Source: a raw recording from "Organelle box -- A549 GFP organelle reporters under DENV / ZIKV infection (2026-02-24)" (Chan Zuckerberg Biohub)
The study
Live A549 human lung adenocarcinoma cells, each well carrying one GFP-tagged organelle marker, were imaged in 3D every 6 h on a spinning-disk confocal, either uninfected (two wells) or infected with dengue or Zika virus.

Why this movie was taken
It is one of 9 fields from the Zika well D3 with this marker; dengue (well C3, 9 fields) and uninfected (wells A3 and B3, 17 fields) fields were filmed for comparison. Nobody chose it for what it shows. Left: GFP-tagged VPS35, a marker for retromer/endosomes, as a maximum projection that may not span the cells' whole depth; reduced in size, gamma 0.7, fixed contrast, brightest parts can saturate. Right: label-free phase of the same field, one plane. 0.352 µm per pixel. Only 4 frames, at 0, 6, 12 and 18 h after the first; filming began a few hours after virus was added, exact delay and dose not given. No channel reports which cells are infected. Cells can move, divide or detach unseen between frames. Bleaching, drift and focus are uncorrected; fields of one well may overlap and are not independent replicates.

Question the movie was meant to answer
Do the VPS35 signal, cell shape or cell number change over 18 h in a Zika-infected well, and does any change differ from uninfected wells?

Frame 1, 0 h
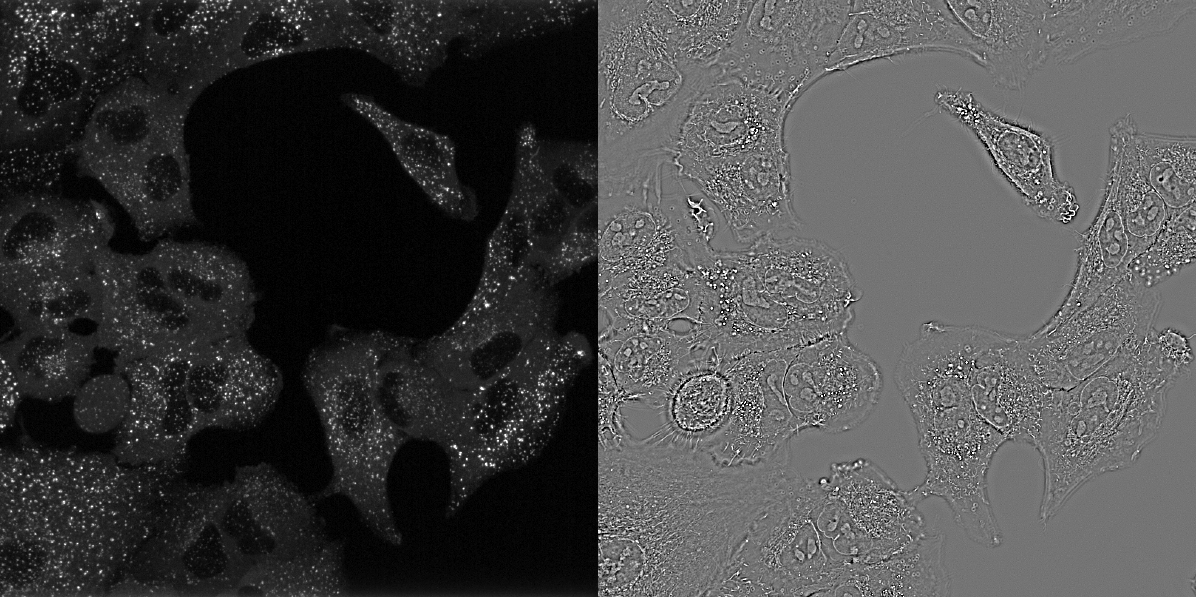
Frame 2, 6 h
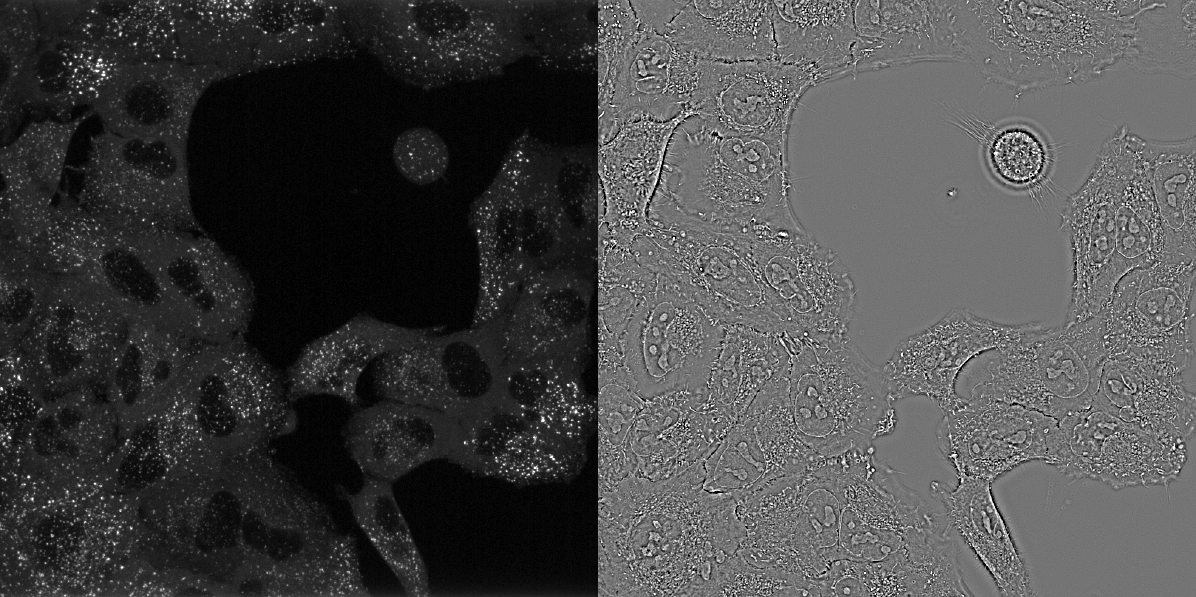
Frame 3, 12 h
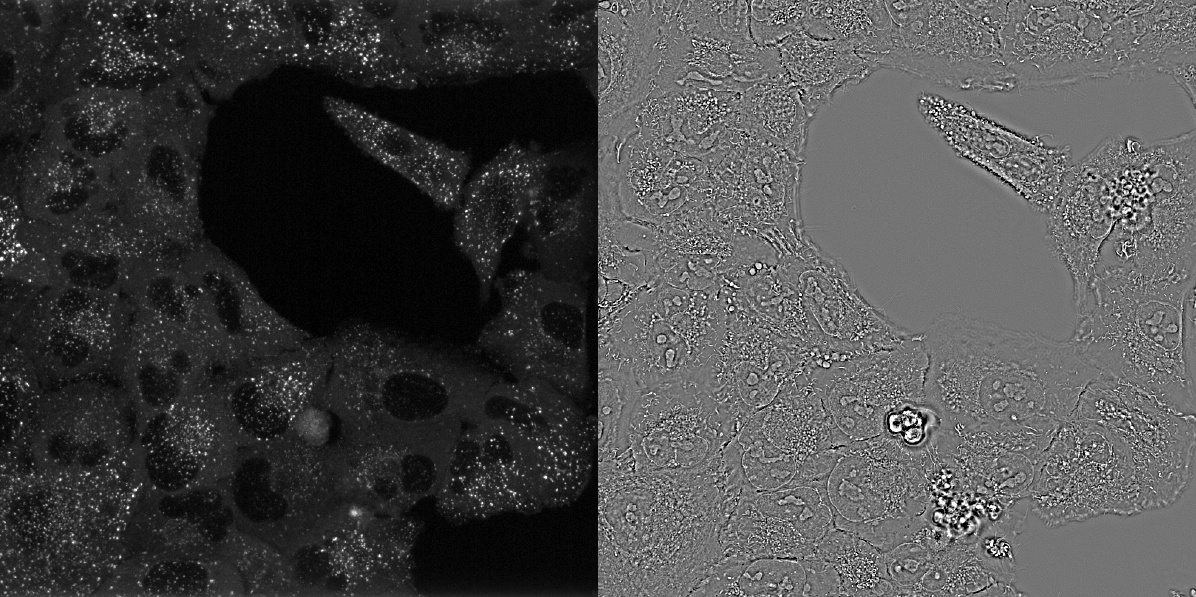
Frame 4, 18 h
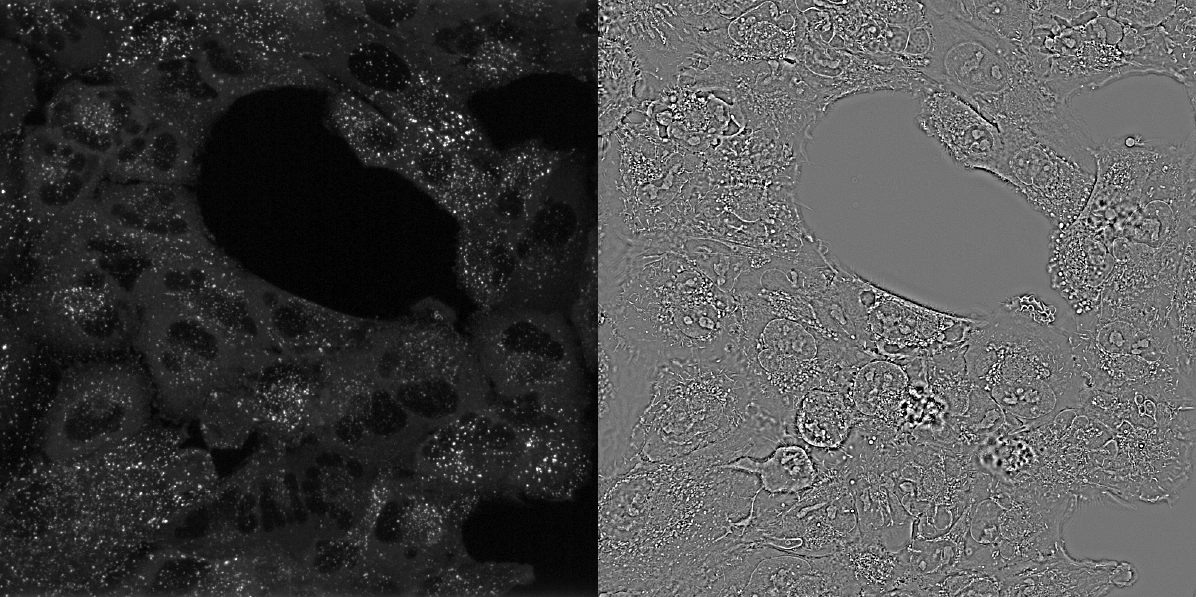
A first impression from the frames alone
Cells divide their cytoplasm around many VPS35-free compartments, including rings round an endosome core and a row of nearly parallel fingers. Seen: at 18 h some cells contain several rounded or finger-like spaces that exclude cytosolic VPS35. At the lower centre one set rings a core of fine puncta, and beside it narrow spaces lie side by side. Inference: the two geometries may have different causes. The ring fits a nucleus lobed round a juxtanuclear body. The row could be a folded or fragmented nucleus drawn out along cytoskeletal cables, several small nuclei after failed mitosis or fusion, or swollen ER. Earlier notes give a by-eye excess over uninfected fields (4 to 12 against 0 to 3 cells per field). The parallel arrangement is not explained by a simple kidney-shaped nucleus.

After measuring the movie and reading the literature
Lobed nuclei in a Zika-infected well, excess unproven
In one field of a Zika-infected well, some lung cells contain many dark compartments that look like lobes of nuclei, including one ring and one row of fingers; simpler lobed nuclei also occur in dengue and uninfected wells, so a link to Zika is unproven.

What could not be tested comes first. No channel marks DNA, lamin, ER or infection, and the z-stack is unavailable, so nuclear identity is inferred and any viral cause is untested. An automated count of clustered dark compartments did not separate Zika from uninfected fields (8 and 5 against 8, 0 and 1).

What is seen: at 18 h some cells in this Zika-well field have cytoplasm divided by many VPS35-poor compartments: one ring of about 6-8 round fine puncta, one neighbouring row of 4-5 nearly parallel fingers, and small rounded sets at the upper left. They are not gaps. GFP in all 16 measured compartments (0.014-0.026) lies in the range of evident nuclei (0.013-0.028), below cytosol (0.038-0.076) and above gaps (0.004-0.006).

Phase favours nuclei for the lower group: arcs like nuclear envelopes and nucleolus-like bodies. It is imperfect: outlines coincide only partly, and phase texture failed to tell nuclei from cytosol. Some upper-left spaces may be vacuoles. At 12 h the area holds C-shaped nuclei hugging endosome cores, but no nucleus could be tracked.

Is the form commoner in the Zika well? Partly blind scoring of shuffled crops gave clear multi-compartment sets in 7 of 21 Zika, 1 of 10 dengue and 2 of 33 uninfected nuclear crops (p=0.020). Five of the seven come from the field chosen because it showed the effect. Without it the comparison is 2 of 10 against 2 of 33. Lobed nuclei were present at 0 h and in uninfected wells. All Zika crops come from one well. The finger row occurs in 1 of 6 movies, and overlapping nuclei in a maximum projection could have made it.

Nearest print: Zika-infected neural progenitors have multilobular nuclei round a central viral compartment in 60-70% of infected cells, reduced by a mitosis-blocking inhibitor and much weaker in other lines tested (PMC9093132). In astrocytoma cells the viroplasm bends the nucleus into a bean (PMC8699624). In A549 without virus, TGF-beta increases dysmorphic nuclei through vimentin (PMC11647624). What is left as new is one finger row and a possible, unproven excess in A549.

Verdict: a real pattern, most likely lobed nuclei, of a known kind; Zika dependence undecided. The archive's 3D phase and predicted-nucleus channel, blind counts in all 35 fields, and lamin, DNA and dsRNA stains would decide.

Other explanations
(1) Baseline A549 lobulation or crowding with no viral role, about 0.5. For: lobed nuclei at 0 h in this field, 2 of 3 uninfected fields, overlapping automated counts. Against: crops 7/21 v 2/33.
(2) Several small nuclei or micronuclei after abnormal mitosis, about 0.3 for the main lower set. For: separate rounded compartments; published Zika multilobed nuclei reduced by a CDK inhibitor that blocks mitosis. Against: no division seen, but 6 h gaps make this weak; that paper found it in progenitors, little in other cells.
(3) Nucleus moulded by a perinuclear replication compartment, about 0.3. For: bean-shaped nuclei beside Zika viroplasm in print; C-shaped nuclei at 12 h in the same area. Against: C shapes also occur in uninfected fields; no viral marker.
(4) Swollen ER or vacuoles, about 0.1 lower set, 0.35 upper left. For: smooth dark-rimmed spaces in phase. Against: nucleolus-like bodies and envelope arcs in the lower set.
(5) Overlap of nuclei from two or three cells in projection making the row, about 0.3; cannot be excluded.
(6) Gaps between thin cells, about 0.05 for the fingers: GFP there is about 3-5 times that of true gaps.
These overlap and need not sum to one.

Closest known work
NEAREST, PMC9093132 (opened): Zika-infected human neural progenitors have multilobular nuclei at the periphery round a central NS1/PNKP body, 60-70% of infected v under 10% of mock cells, lobes bounded by lamin B1, attributed to mitotic catastrophe. Same: many lobes round a central body. Differs: fixed, stained progenitors; reported as not induced, or less frequent and severe, in U-2 OS, Vero and HEK293. Left as new: only an A549 example and one finger row, infection unproven.
PMC8699624 (opened): SNB19 cells; toroidal Zika viroplasm with concave bean-like nucleus; similar toroids with dengue. Differs: one concavity.
PMC11647624 (opened): lobulated nuclei with vimentin at concavities; in A549, TGF-beta increases dysmorphic nuclei through vimentin. Same cell line, no virus.
PMC10754076 (opened): live perinuclear convergence of Zika replication compartments; no lobed nuclei in passages read.
PMC10766649 (opened), PMC13517270 (opened): searched words gave nothing on lobed nuclei.
PMC12968617, PMC5180086 (not opened; abstract or opening only): vimentin cage; mitosis abnormalities in progenitors. Cortese 2017, recalled for kidney-shaped nuclei, was not available.

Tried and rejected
Automated clustering of small dark regions: did not separate conditions; it rose with time in Zika (1 to 8, 0 to 5) but also in one uninfected field (0 to 8), and was already 6 at 0 h in dengue. Phase texture as nucleus test: sd overlapped between nuclei, fingers, small compartments and cytosol; uninformative. Tracking nuclei from 12 to 18 h: cells move too far. Gap explanation rejected on GFP level. Not run: blind scoring of 0 h crops; scoring of all 35 fields (only 5 other movies could be opened).

